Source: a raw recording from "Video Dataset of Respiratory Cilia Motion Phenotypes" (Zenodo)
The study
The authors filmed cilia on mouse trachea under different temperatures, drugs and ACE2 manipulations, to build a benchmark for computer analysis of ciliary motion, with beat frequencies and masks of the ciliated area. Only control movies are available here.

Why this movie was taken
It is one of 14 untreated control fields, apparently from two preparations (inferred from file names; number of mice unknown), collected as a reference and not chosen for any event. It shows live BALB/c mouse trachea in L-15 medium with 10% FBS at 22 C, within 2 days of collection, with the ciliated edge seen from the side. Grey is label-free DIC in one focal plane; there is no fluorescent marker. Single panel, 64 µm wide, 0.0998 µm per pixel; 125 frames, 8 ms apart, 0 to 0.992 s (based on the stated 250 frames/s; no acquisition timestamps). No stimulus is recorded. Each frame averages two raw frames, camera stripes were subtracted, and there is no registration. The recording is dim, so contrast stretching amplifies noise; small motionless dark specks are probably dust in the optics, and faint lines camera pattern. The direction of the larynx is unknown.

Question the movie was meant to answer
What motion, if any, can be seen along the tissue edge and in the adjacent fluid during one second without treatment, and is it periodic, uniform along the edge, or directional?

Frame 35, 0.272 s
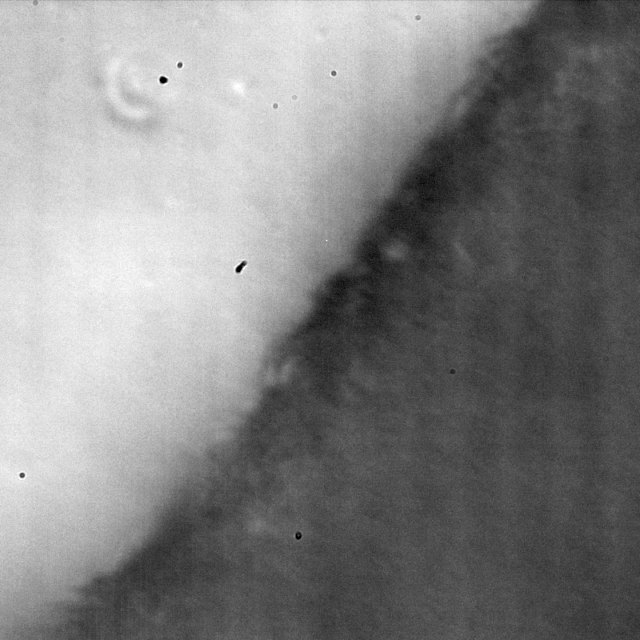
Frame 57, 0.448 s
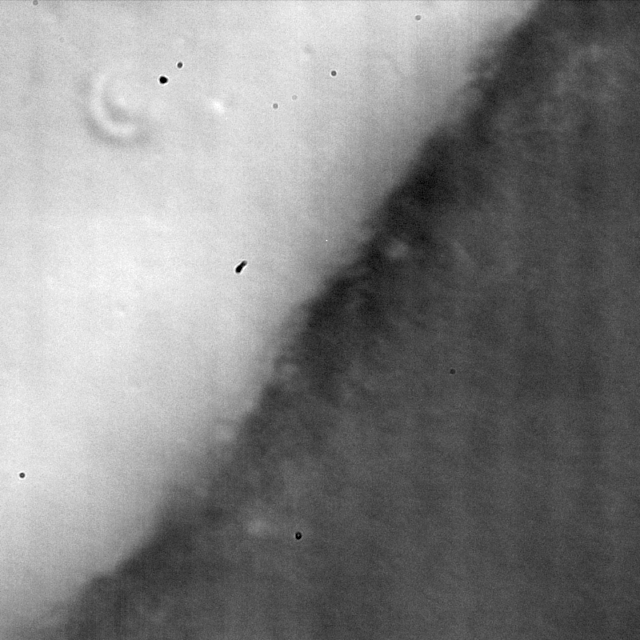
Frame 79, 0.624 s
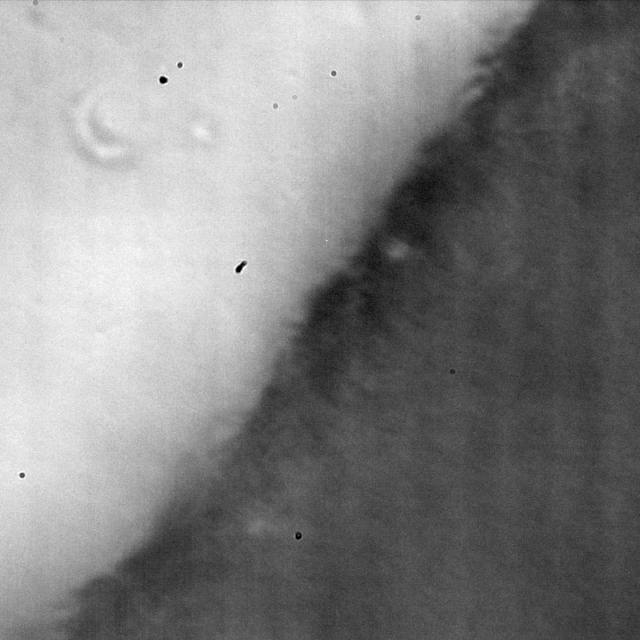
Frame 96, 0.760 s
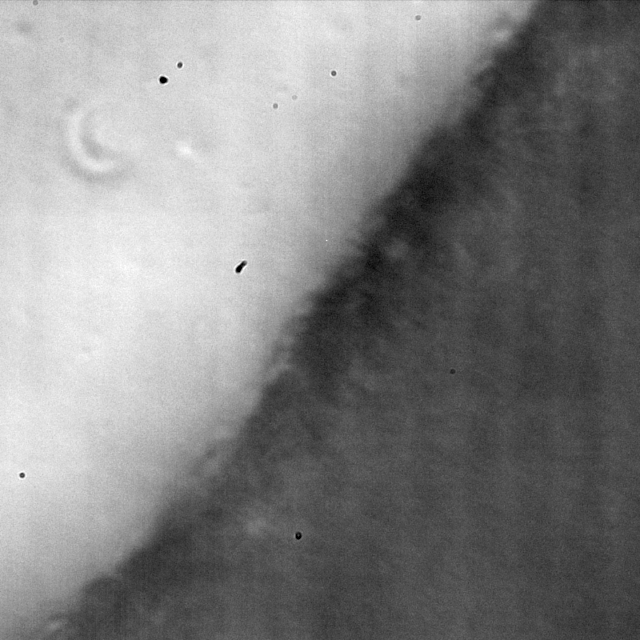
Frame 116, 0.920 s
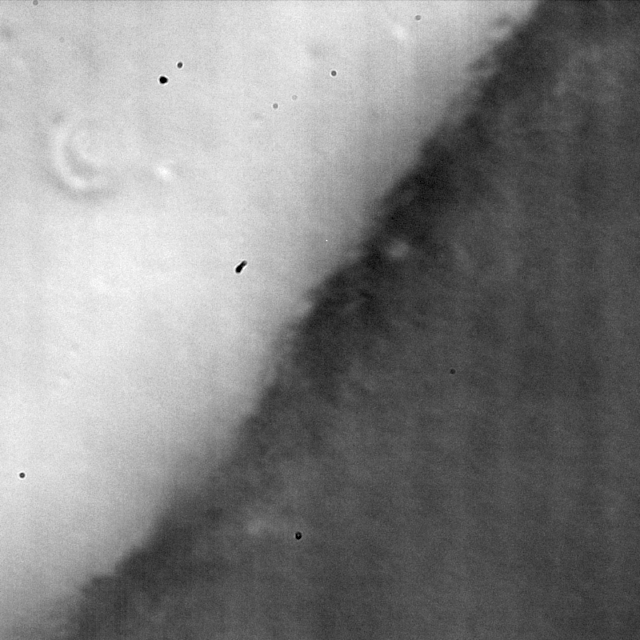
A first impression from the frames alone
Two ciliary patches seem to run at different rates and slip in phase within the second. In the sampled frames a low bright streak near the upstream end is clearest at about 0.272, 0.368, 0.560, 0.648 and 0.928 s, which fits one period near 94 ms. A similar streak at the midway shoulder is clearest at about 0.272, 0.424, 0.592 and 0.680 s, which fits about 82 ms. The two appear together at 0.272 s, but at 0.592 s only the midway streak is up, close to half a cycle after the upstream one. Two such rates would drift through a full cycle in roughly 0.65 s. If so, no fixed metachronal phase relation joins these patches, and a wave direction read from a few beats would depend on when it was read. It is inference that each patch has its own oscillator and that fluid coupling over about 30 µm is too weak to lock them. The notes report unequal periods but not the changing phase relation.

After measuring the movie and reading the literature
Some neighbouring cilia patches beat at unlocked rates
Along one mouse-windpipe edge, some stretches of cilia beat at different steady rates (about 10 to 17 beats per second) and at least one pair about 10 µm apart slips past each other within half a second, although the two patches originally named mostly stay within about half a beat of each other.

The first reader proposed that two patches of the ciliary fringe, about 13 µm from the upper right end and at the midway shoulder, beat with periods of 94 and 82 ms and so slip a full cycle in 0.65 s. I straightened the fringe and measured frequency and phase in all 125 frames.

The result against it comes first. The upstream period is right (10.65 Hz), but 38-43 µm beats at 11.1-11.35 Hz, not 12.2. The midway streaks came from 44.3, 42.5, 41.7 and 41.7 µm, so their times mix place and period. Between 13 and 41-44 µm the phase drifts 0.25-0.54 cycle over 0.87 s in nine of nine filter and depth settings. Some nearby readings drift more (38 µm, inner band: 0.68-0.97 cycle), and 47 µm, where the rate is near 11.9 Hz, cannot be read reliably.

The general idea holds at another place. A 13.0 Hz stretch at 24-29 µm slips against the upstream patch by about two cycles, at 2.2-2.3 Hz, in nine of nine settings. Nearly every brighter pixel in each stretch agrees on its own rate, with second harmonics. In this movie 8 of 11 pairs of windows 10 µm apart differ by over 1 Hz in both half-clips. In three other control fields only 8 of 24 do, with at least one in each; ctl_2 is the one strong repeat. So patches of different rate exist in all four fields measured, but unlocked neighbours are not shown to be the rule. If the beat were very irregular, a shared rate could give such a difference in 9-27% of pairs; with a steady beat, in none of 300.

The cause is untested. No cell borders are visible, one second is short, and nothing was perturbed, so separate oscillators per cell and weak coupling are inference. Distance alone does not explain it: 16 of 35 pairs at 10 µm and 10 of 23 at 30 µm differ. A side view also adds cells at different depths, and mixed pixels at 38-44 µm show this probably happens; slipping patches may not be true neighbours. Frame averaging acts on the whole picture alike and cannot create place-dependent rates.

This is a known kind of behaviour. In zebrafish nose, frequency patches that match single cells best restrict synchrony to local domains (PMC9940908); in Volvox, full-cycle slips produce wave defects (PMC4528573). What is left is a mouse-trachea example with a phase trace. The dataset record gives one frequency per video, which hides a range of 10.3-17.3 Hz here; the dissertation could not be checked.

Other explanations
1. The named pair has fixed rates of 94 and 82 ms and slips a cycle in 0.65 s. For: streak times in sampled frames; 11.9 Hz at 45-47 µm; larger drift (0.68-0.97 cycle) at 38 µm in the inner band. Against: 11.1-11.35 Hz at 38-43 µm and 0.25-0.54 cycle at 41-44 µm in 9 of 9 analyses. About 5% at 40-44 µm; undetermined at 47 µm.
2. Superposition in depth: a side-view DIC image adds cells at different depths. Supported at 38-44 µm, where 71% of the brighter pixels peak near 11 Hz and 26% near 13 Hz, and in the extreme depth bands at 26-28 µm. It can produce false double peaks, drifts and amplitude collapses. It cannot easily give the clean 12-18 vs 24-29 µm split, and still needs cells of different rates, but two slipping patches may not be true surface neighbours.
3. One common rate with noisy phase. Little noise: 0 of 300; strong noise: 9-27% of pairs. About 10% for the main pair.
4. Artefact of processing. Pair-averaging of frames acts equally on the whole picture and only damps fast motion; averaging in 3 µm windows was checked pixel by pixel; phases used a fixed filter, tested at three widths. Selection of stills did produce the reader's 82 ms. Under 3% for the all-frame result. Absolute Hz depends on the stated frame rate.

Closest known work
Nearest: PMC9940908 (opened, passages read): zebrafish nose and brain. Beat frequency is heterogeneous and organised in patches, stable over time; in the nose a cell's frequency matches its patch better than the rest; coherence drops at about 20 µm (nose) and 30 µm (brain). Same conclusion; differs in species, tissue and en face view. Left as new: only the mouse-trachea side-view example with a continuous phase-slip trace.
PMC4528573 (opened, passages read): Volvox. Waves are interrupted by phase defects where one group slips a full cycle, with double spectral peaks between groups. Same signature; different organism.
PMC6467870 (opened, passages read): human airway cultures do not beat uniformly and have a measurable coordination length; no phase-slip trace in the passages read.
PMC7468155 (opened, passages read): mouse trachea, nearby ciliated cells start beats at different times; mean frequency of the recorded region only.
PMC8827335 (opened, passages read): trachea of six other species; area-averaged frequency, mean wave direction.
Ramirez-San Juan 2020 (Nat Phys) was seen only in a reference list and not opened.

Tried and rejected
Peak-picking streak times from single spots: too irregular to define a period. Phase at 47 µm: depends on filter and depth. Local wave gradient over time: at 28-32 µm it changes sign from about -0.3 to +0.35 rad/µm early in the clip; it was not tested against noise and the first bin is near the filter edge, so the reader's point that wave direction depends on when it is read stays a lead. First frequency maps of all movies ran out of memory; repeated at half size. Wavelength varies with depth in the fringe, so no precise value is claimed. Windows unstable between half-clips or at the search limit were dropped: 2 of 16, 3 of 16, 1 of 13 and 5 of 14. Dropping unstable windows may favour clear patches.

